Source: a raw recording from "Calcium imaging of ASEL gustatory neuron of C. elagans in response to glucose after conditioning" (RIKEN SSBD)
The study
Calcium is recorded in the taste neuron ASEL of adult C. elegans while glucose at the nose is stepped down and back up. The collection compares naive wild type (control), glucose-conditioned wild type and glucose-conditioned unc-13(e51), a mutant defective in synaptic transmission.

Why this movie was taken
It is one recording of the conditioned unc-13(e51) group, not chosen for what it shows. The worm spent the night on a NaCl-free plate with 100 mM glucose and is held in a microfluidic device. ASEL expresses the FRET indicator YC2.60; no label marks structures. Three panels show one field: CFP (left), YFP (middle, same grey scale), and YFP/CFP ratio (right; blue 1.6 or less to red 4.2 or more, higher with more calcium, brightness following total fluorescence). Colour at dim edges or in autofluorescent tissue is not a calcium readout. 241 frames, about 0.54 s apart, about 130 s; 0.4 µm per pixel. Glucose: 15 mM, then 0 mM from about frame 101 (54 s), 15 mM again from about frame 201 (108 s); switch frames are inferred. Background-subtracted and smoothed; no motion, bleaching or bleed-through correction, so movement and focus also change brightness.

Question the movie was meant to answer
Does the YFP/CFP ratio in ASEL change when glucose is removed or returned in a conditioned unc-13 mutant, and if so, when and in which direction?

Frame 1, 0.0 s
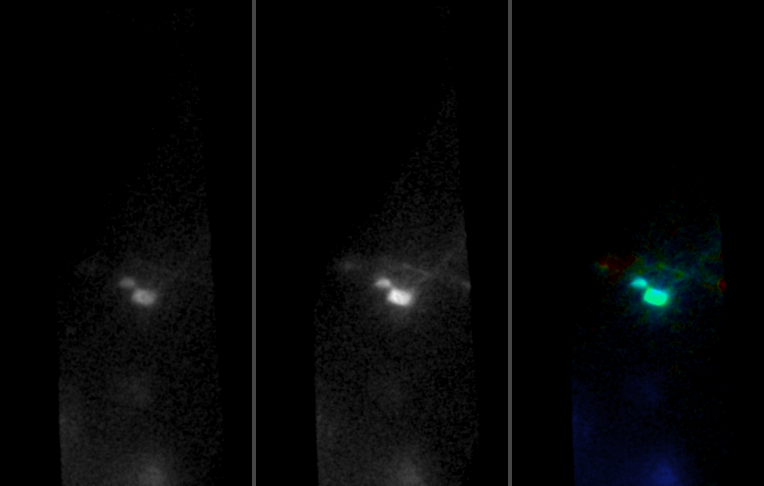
ASEL is a ciliated taste neuron whose dendrite reaches the nose and whose axon joins the nerve ring. In salt sensing, known from other work, ASEL is excited by NaCl increases: a receptor guanylyl cyclase raises cGMP in the cilium, TAX-2/TAX-4 cation channels open, and depolarization recruits the voltage-gated calcium channel EGL-19, which is needed for calcium to rise in the cell body (PMC6401061). How glucose engages this machinery cannot be read from this frame. In YC2.60, calcium-bound calmodulin folds onto its target peptide and brings CFP close to YFP, so the YFP/CFP ratio rises.

The unc-13 mutant poorly primes synaptic vesicles, so most fast chemical input to ASEL should be lost, while neuropeptide release and gap junctions may persist. Removing and returning glucose therefore asks whether ASEL can respond largely on its own after overnight conditioning.

The worm is now in 15 mM glucose. The large, bright body is probably the ASEL soma, and it has a lower-middle ratio, roughly 2.4 to 2.5, well short of saturation, so calcium could be seen to rise or fall. The smaller body touching it, at a slightly lower ratio, could be a swollen part of ASEL or another expressing cell. Faint strands beside them are probably neurites, too dim for a reliable ratio. A single frame cannot show whether this baseline is steady.

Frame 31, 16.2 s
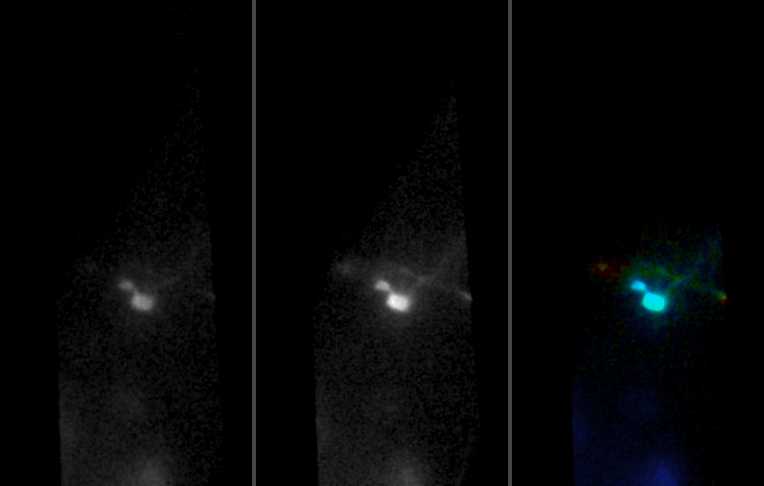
ASEL's ratio settles slightly lower while glucose is still constant at 15 mM, so this is baseline behaviour, not a response to a glucose step. The probable soma falls from about 2.45 to nearer 2.2 by about 7-9 s, partly recovers to 2.3-2.4 by 13-14 s, then dips again. The smaller body beside it also ends slightly lower, which fits shared calcium within one cell but would equally follow from a shared optical effect.

The head shifts back and forth by only 2-3 µm, and the ratio does not follow its position: ASEL reads low and high at the same place. In-plane movement is therefore a weak explanation for the wobble; small calcium fluctuations, measurement noise or focus could each produce it. The ratio stays a little below its start even when the cell returns to nearly its original position. That residual could be calcium relaxing after illumination began, or YFP bleaching; the partial recovery argues against bleaching alone. A convincing glucose response must exceed this wandering and follow the switch.

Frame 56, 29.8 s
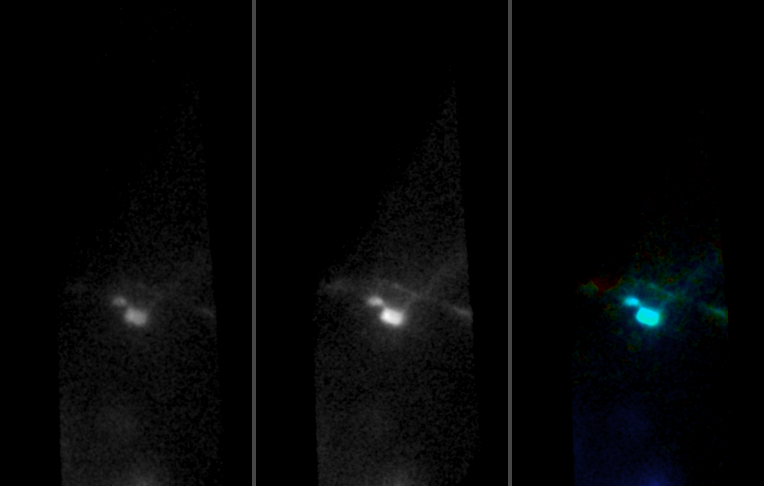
ASEL shows a brief, spontaneous calcium rise here: glucose stays at 15 mM and the inferred switch is still about 24 s away. The probable soma holds at about 2.2-2.3 until 24.9 s, edges up at 25.5 s, stays near 2.7 from 26.5 to 27.6 s, and declines through 2.4 at 29.2 s to 2.2 at 29.8 s. The rise lasts about 4 s over several consecutive frames and clearly exceeds the earlier wobble.

CFP dims slightly while YFP brightens, as increased FRET predicts, and the head barely moves during the rise; it slides along the body axis only as the ratio is already returning. Movement is therefore an unlikely cause. The smaller body rises only weakly, by 0.1-0.2, which also argues against an optical shift common to both. It may be another cell, or a part of ASEL that this small event hardly reaches.

The course suggests short-lived calcium entry followed by clearance over 2-3 s. In unc-13 it could arise within ASEL or through gap junctions or neuropeptides. A later glucose response must stand out from such transients too.

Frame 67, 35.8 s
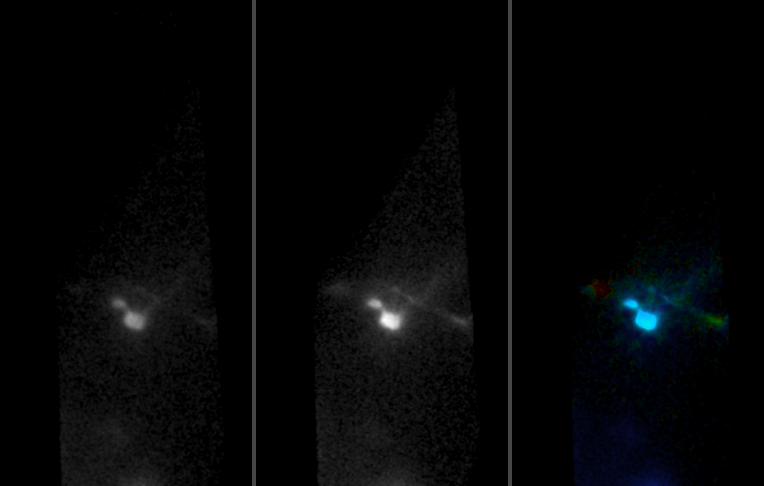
ASEL's calcium baseline is still wandering under constant 15 mM glucose, and it ends this interval lower, about 18 s before glucose is due to be removed. The probable soma's ratio edges up from about 2.2-2.3 to roughly 2.4 near 32.5 s, then slides to about 2.1 by 34.7-35.8 s. The small rise is within earlier wobble; the decline continues over several frames and reaches slightly below the earlier lows.

If it is calcium, entry has probably eased while pumps and exchangers keep clearing it, as could happen if the membrane hyperpolarizes slightly. But the smaller body also drops a little, and the soma shifts and changes outline as the ratio falls, so a change in focus or tilt could contribute; bleaching alone would not explain the rise first. The passing neurite looks higher in ratio at the end, but it is too dim to show opposite calcium behaviour. ASEL therefore approaches the step from a drifting baseline, and a later decrease would need to be distinguished from this trend.

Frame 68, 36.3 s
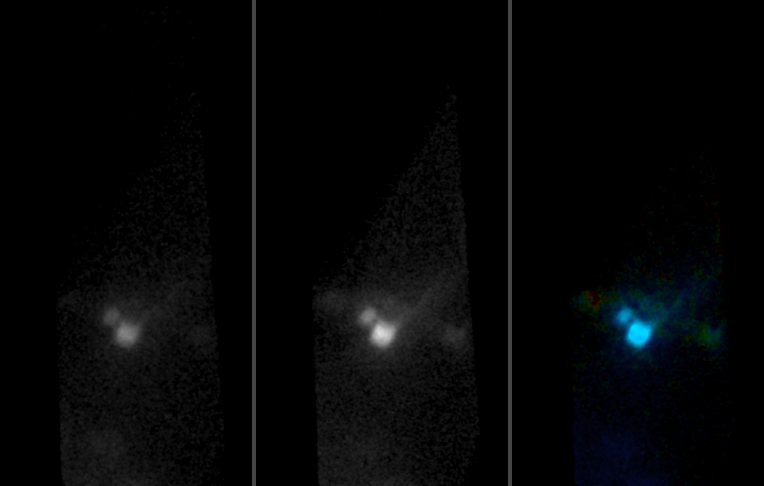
The worm's head moves abruptly here, but ASEL's calcium appears to stay low. Within half a second the probable soma and its smaller neighbour shift together by roughly two-thirds of a soma width, and both blur and dim in CFP and YFP. The neurite that was sharp becomes a diffuse patch, so the tissue probably also moved in depth. unc-13 mutants are known to move very poorly, so this could be residual muscle contraction or passive displacement by fluid in the device; glucose has not yet been switched.

The soma's ratio stays near 2.1, at most slightly lower, and the smaller body's slight drop is hard to trust as it dims. Because a clear defocus barely alters the soma's ratio, focus alone becomes a somewhat weaker explanation for the preceding decline, though one movement cannot exclude it. There is also no sign that this movement triggers calcium entry into ASEL.

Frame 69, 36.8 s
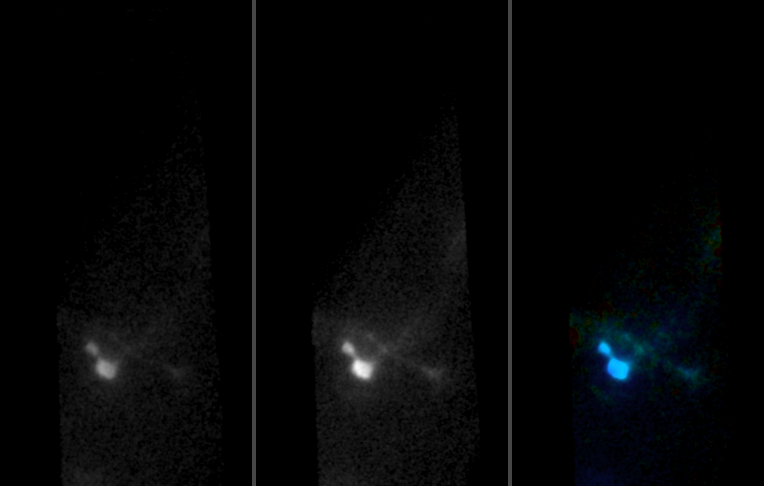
The worm's head keeps moving, now faster, while ASEL's calcium stays low or eases slightly further. The probable soma and its neighbour travel together by about 16 µm, roughly two soma lengths, in half a second. Both become sharper and brighter in CFP and YFP, so the tissue has probably come back toward focus. Weak residual muscle contraction or displacement by fluid in the device could still cause this; glucose remains at 15 mM.

The soma's ratio slips from about 2.1 to nearer 2.0, a step within frame-to-frame wobble. It does not recover as the cell sharpens, which further weakens defocus as the cause of the earlier decline, though tilt or changing background could contribute. Low resting calcium entry is therefore the simpler reading, and this larger movement triggers no visible rise either.

A narrow bridge between the two bodies is clear again. In other ASEL recordings of this collection, in unc-13 and wild type alike, a similar bead or lobe hangs on a thin neck from the labelled soma, so the smaller body is more probably a swollen part of ASEL than a touching neighbour, although this view alone does not prove it. The refocused neurite no longer shows the higher ratio seen while dim, so that was probably not calcium.

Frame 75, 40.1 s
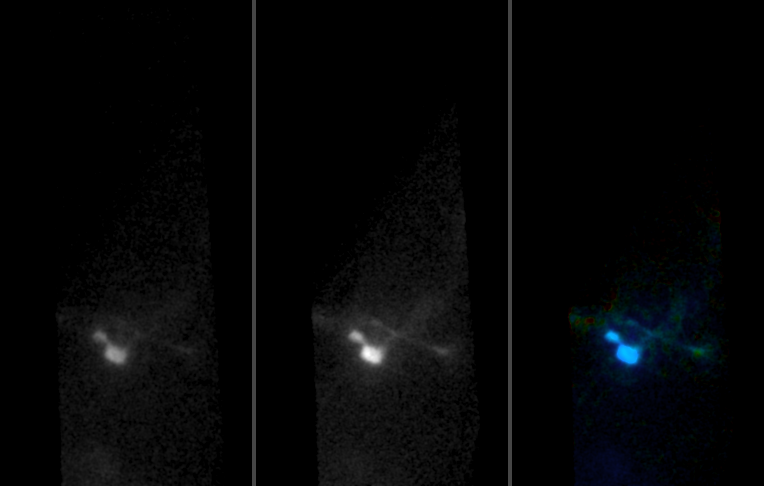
ASEL's calcium settles at a low level, with glucose still at 15 mM and about 14 s left before its removal. The probable soma holds near 2.0-2.1 for over 3 s, so the earlier decline has levelled off. Calcium leak and clearance are probably near balance, and the ratio remains above the scale's floor, leaving some room to see a fall.

The head pauses after its fast displacement, then from about 38 s drifts roughly three-quarters of a soma width, slowly at first. ASEL's ratio stays flat, so neither this drift nor the recent larger movement is followed by a calcium rise. The smaller body dips briefly and recovers, within wobble; its bridge to the soma persists, but this still cannot distinguish one cell from touching neighbours.

A fine process now looks clearer, curving past the soma and crossing to a brighter spot, perhaps ASEL's axon in the nerve ring. That spot's ratio jumps between successive frames in weak CFP, so its higher value is not evidence of local calcium entry.

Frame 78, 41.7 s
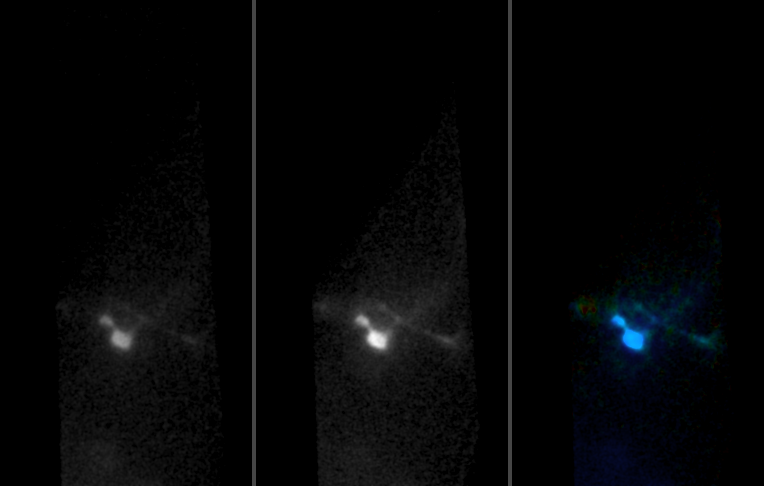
ASEL's calcium remains low and steady while glucose is still at 15 mM, about 12 s before its expected removal. The probable soma's ratio stays near 2.0, with any slight fall no larger than its usual wobble, which fits calcium leak and clearance still being near balance. The smaller body also stays low, and its connection to the soma persists.

The head continues its drift along the body axis, carrying both bodies about three-quarters of a soma width. Most of that comes in the first half second, and it slows afterwards. No calcium rise follows, so ASEL again shows no visible response to head displacement, whether weak muscle contraction or fluid in the device moved it.

The possible axon's bright spot stretches into a short streak, and its higher ratio fades while the soma stays unchanged. In such weak CFP, this supports a noise or focus effect rather than local calcium clearance.

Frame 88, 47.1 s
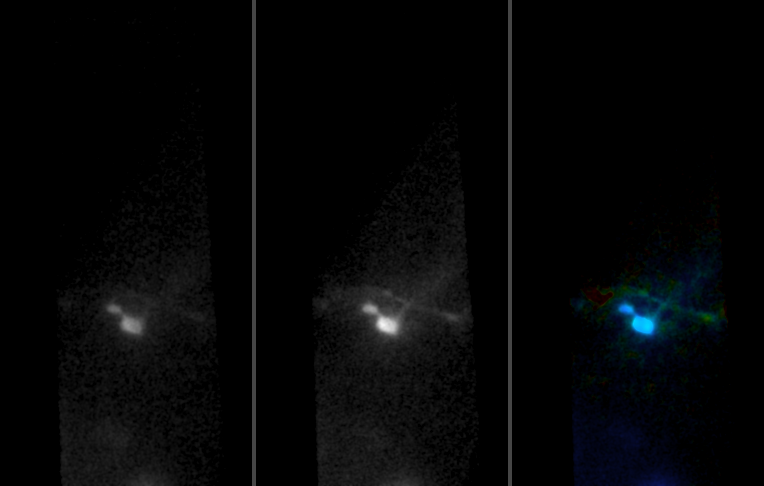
ASEL's calcium stays near its low baseline and perhaps edges up at the end, with glucose still at 15 mM and about 7 s left before its expected removal. The probable soma's ratio holds near 2.0 until about 46 s, then reaches roughly 2.1 at 46.6-47.1 s. If real, slightly more calcium is entering than pumps clear, but the step is within earlier wobble, and the smaller body does not clearly follow it.

The head advances, pauses with a slight reversal, then advances again, about three-quarters of a soma width in all. The late ratio change coincides with that last advance and a change in the soma's outline, so tilt or focus could produce it.

The reorientation brings out a process leaving the soma and meeting the fine strands beside it, probably one of ASEL's own neurites. This strengthens the larger body's identification as a neuronal soma. The high-ratio patch beside the smaller body lies in dim tissue and is not evidence of calcium.

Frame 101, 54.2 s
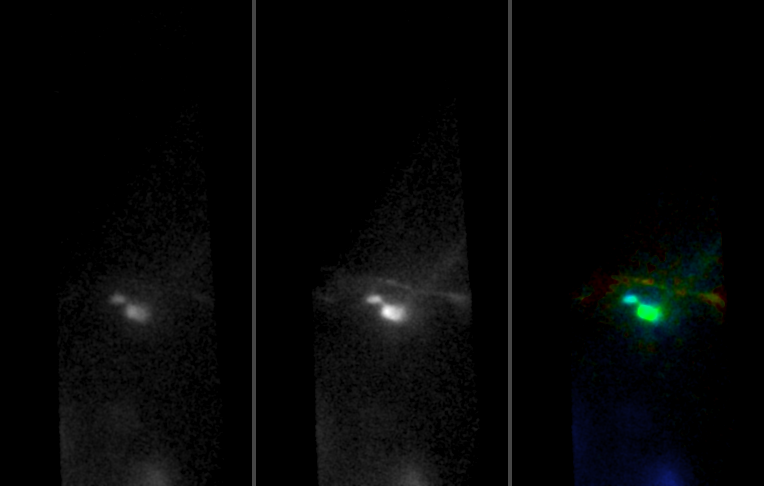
ASEL's calcium now rises, just around the inferred removal of glucose. The probable soma stays near 2.1 until about 51 s, edges to about 2.2 at 52 s and 2.3 at 53.1 s, then climbs faster to roughly 2.7 by 54.2 s. The soma's CFP dims while its YFP stays bright, as expected when calcium increases FRET, and the head moves only slightly during the steepest rise, so focus is an unlikely main cause. Depolarization opening voltage-gated channels is a probable route of entry.

The slow first increase precedes the inferred switch by about 2 s. In three other recordings of this collection, two unc-13 and one naive wild type, the ratio turns up only at about this frame or the next, so the switch time is probably right and the slow foot probably began spontaneously. The rise so far only matches the 27.6 s transient; persistence would help separate them.

The smaller body rises more weakly, to about 2.4, and the probable axon strand also shifts upward. This fits the two bodies being one cell, although soma glow could contribute, and the strand's CFP remains very dim.

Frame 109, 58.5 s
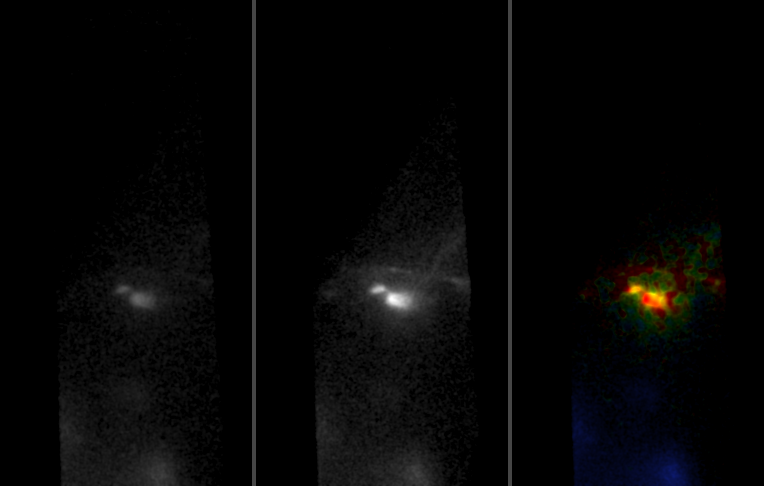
ASEL mounts a large, sustained calcium rise as glucose is removed. The probable soma's ratio climbs from about 2.7 to 3.7 between 54.2 and 55.8 s, most steeply after 54.7 s, then creeps to roughly 4.0 by 58.5 s, near the top of the scale. CFP fades while YFP stays bright, and the cell barely moves while the rise is steepest, so increased FRET is more plausible than focus. The rise far exceeds and outlasts the 27.6 s transient. Its steepest moment comes within one frame of that in two other unc-13 worms and a naive wild-type worm given the same switch, which makes a glucose-off response likely, although a slow early onset preceded it.

Calcium entry is probably outpacing clearance, first quickly and then nearing balance, though indicator saturation could also flatten the curve. Since this is unc-13, the response probably does not need normal fast synaptic input; neuropeptides or gap junctions remain possible.

The smaller body rises 0.6-1 s later, to roughly 3.7, too strongly for soma glow alone. Delayed spread into a swollen part of ASEL is the likelier reading, with a second responding cell not excluded. Patchiness within the soma and the high-ratio tissue around it reflect weak CFP, not reliable local calcium.

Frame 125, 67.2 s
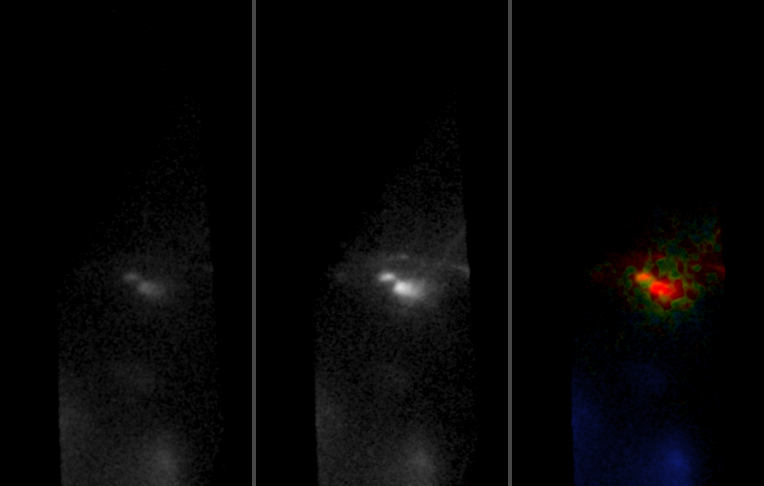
ASEL's calcium stays high through this stretch without glucose, but it fluctuates rather than holding a flat plateau. The probable soma's ratio reaches the top of the scale (about 4.1 or more) at 60.1 s, eases to about 3.5 by 63-64 s, then climbs back to the top at 67.2 s. Even the trough is far above the 2.0-2.1 baseline, so the glucose-off response persists for at least 12 s. Calcium entry probably continues against strong clearance, with their balance shifting; renewed depolarization or release from internal stores could drive the second climb.

Most of that climb comes by 65.5 s with little head movement and with YFP brightening as CFP dims, so focus alone is unlikely. The preceding dip comes with a drop in YFP as the soma's image softens, so part of that brightness loss is optical; weak CFP also exaggerates fluctuations at these ratios. Peaks at the scale limit cannot be ranked.

The smaller body dips and recovers almost in step with the soma, differing only by single-frame scatter, so the delay seen at the first rise is not clearly repeated. Joint swings fit one cell or close coupling better than soma glow.

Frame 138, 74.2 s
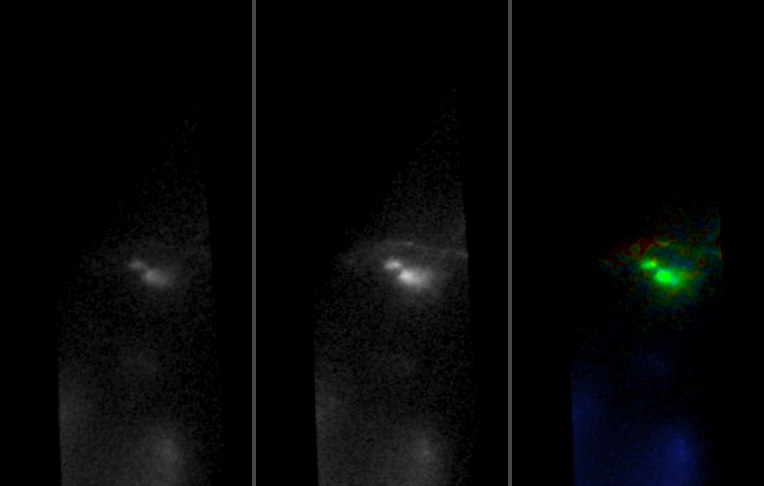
ASEL's calcium now falls steeply even though glucose is still absent, so the glucose-off response is fading on its own, well before glucose returns at about 108 s. The probable soma stays close to the top of the scale, at 4.0 or above, until 69.3 s, then drops to about 3.7 by 70.4 s and 3.1 by 72.0 s. It slows after that, reaching roughly 2.8-2.9 by 74.2 s, still above the 2.0-2.1 baseline. Strong elevation therefore lasts about 15 s.

Calcium entry has probably slowed sharply, with pumps and exchangers clearing the excess. Channel inactivation, repolarization or adaptation of the sensory pathway could each do this, and the ratio cannot tell them apart. CFP brightens by about a fifth while YFP dims, the opposing change expected when FRET is lost. The image also softens during the head's modest drift, but defocus would dim both channels, so focus is unlikely to explain the fall.

The smaller body falls together with the soma, without a clear delay, which fits one cell and does not exclude a coupled neighbour.

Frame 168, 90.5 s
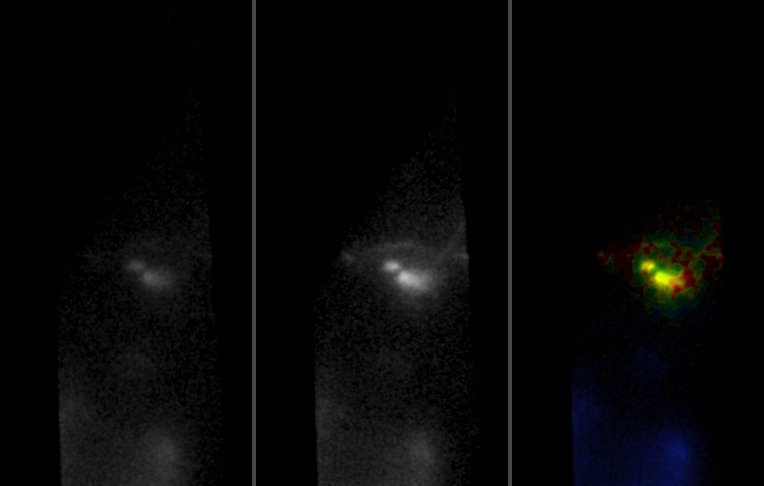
ASEL's calcium swings repeatedly and then rises strongly although glucose has been absent for over 30 s and is not due back for about 18 s, so no solution change explains it. The probable soma goes from about 3.1 at 74.8 s to 2.6 at 78.5 s, back to 3.1 at 81.2 s, then falls to about 2.3 at 84-85.6 s, close to baseline, before reaching roughly 3.6 by 88.8 s and holding near 3.5 at 90.5 s. During this last rise CFP dims by about a fifth while YFP brightens and the cell barely moves, supporting a real calcium increase. A momentary blur at 83.4 s dims both channels, but the fall had begun before it and outlasts it.

The earlier fall was therefore a pause, not lasting adaptation. Renewed depolarization after channels recover from inactivation, or store release, could drive these episodes; glucose absence may keep ASEL excitable. But such a large unprompted rise also weakens the case that removal itself triggered the first, and another conditioned unc-13 worm makes comparable swings in 15 mM glucose.

The smaller body follows each swing with no consistent delay: slightly behind the soma at 87.8 s, level with it half a second later. That favours one cell or close coupling.

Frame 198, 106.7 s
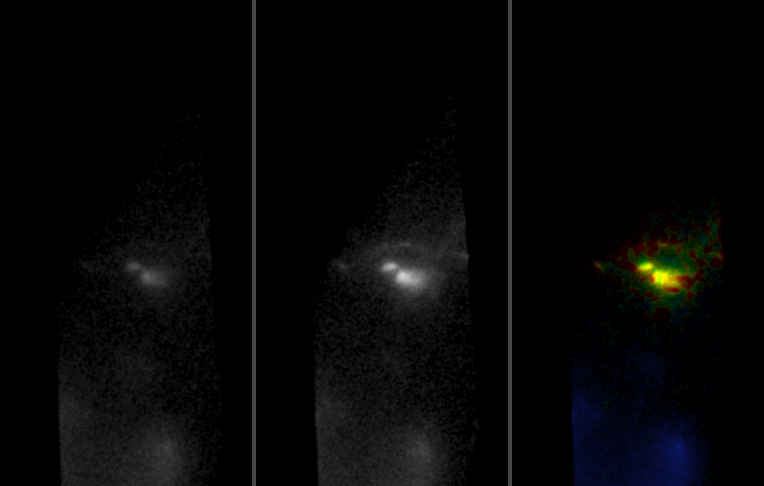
ASEL's calcium keeps rising and falling during the glucose-free period, ending high just before glucose is due back at about 108 s. The probable soma stays near 3.5 until 93.2 s, dips to about 2.9 at 95.3 s, returns to about 3.3 by 97.5 s and 3.5 by 99.1 s, then stays at about 3.4-3.7 through 106.7 s. The dip spans several consecutive frames, about 3 s below its surroundings, with CFP brightening and the head shifting only slightly, so it is a real fall in calcium rather than scatter or focus.

Calcium entry probably weakens briefly, letting pumps pull the level down, then resumes. Even this trough lies well above the 2.0-2.1 baseline before removal, and comparable activity was absent in 15 mM glucose in this worm. This partly restores the case that glucose absence keeps ASEL excitable, although another conditioned unc-13 worm fluctuates as strongly with glucose present, so spontaneous activity remains possible.

The smaller body follows the dip together with the soma, then trails slightly, by about 0.1-0.3 in ratio, from 98.6 s until it matches at about 102 s. From this high level, a fall on glucose return would be readable, but earlier unprompted falls mean its timing and persistence must be convincing.

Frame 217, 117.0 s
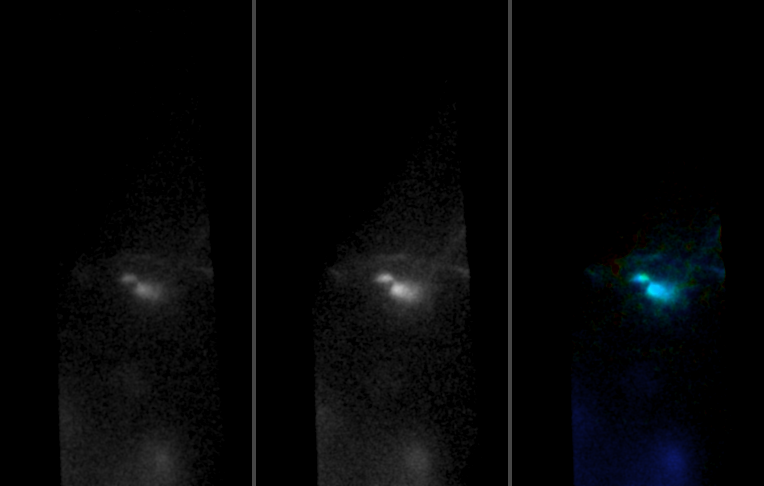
ASEL's calcium falls steadily almost back to its pre-removal level once glucose returns, the opposite direction to the rise around its removal. The probable soma is still near 3.6 at 108.3 s, about the inferred switch, then drops to roughly 3.2 by 110.0 s, 2.9 by 111.6 s, 2.6 by 113.8 s and 2.2 by 117.0 s. CFP brightens relative to YFP, fitting loss of FRET, and most of the fall precedes the modest late head shift.

Glucose probably reduces the drive that was depolarizing ASEL, so calcium entry declines while pumps and exchangers clear the excess. The gradual slope could reflect slow shutdown of entry or slow clearance. Its timing strengthens the case that glucose suppresses ASEL activity in this unc-13 worm, although the dip at 85 s went nearly as low unprompted, so persistence still matters.

The smaller body is lower than the soma at 110.0 s but higher at 115.4 s, so its lag is not consistent, weakening the delayed-spread explanation.

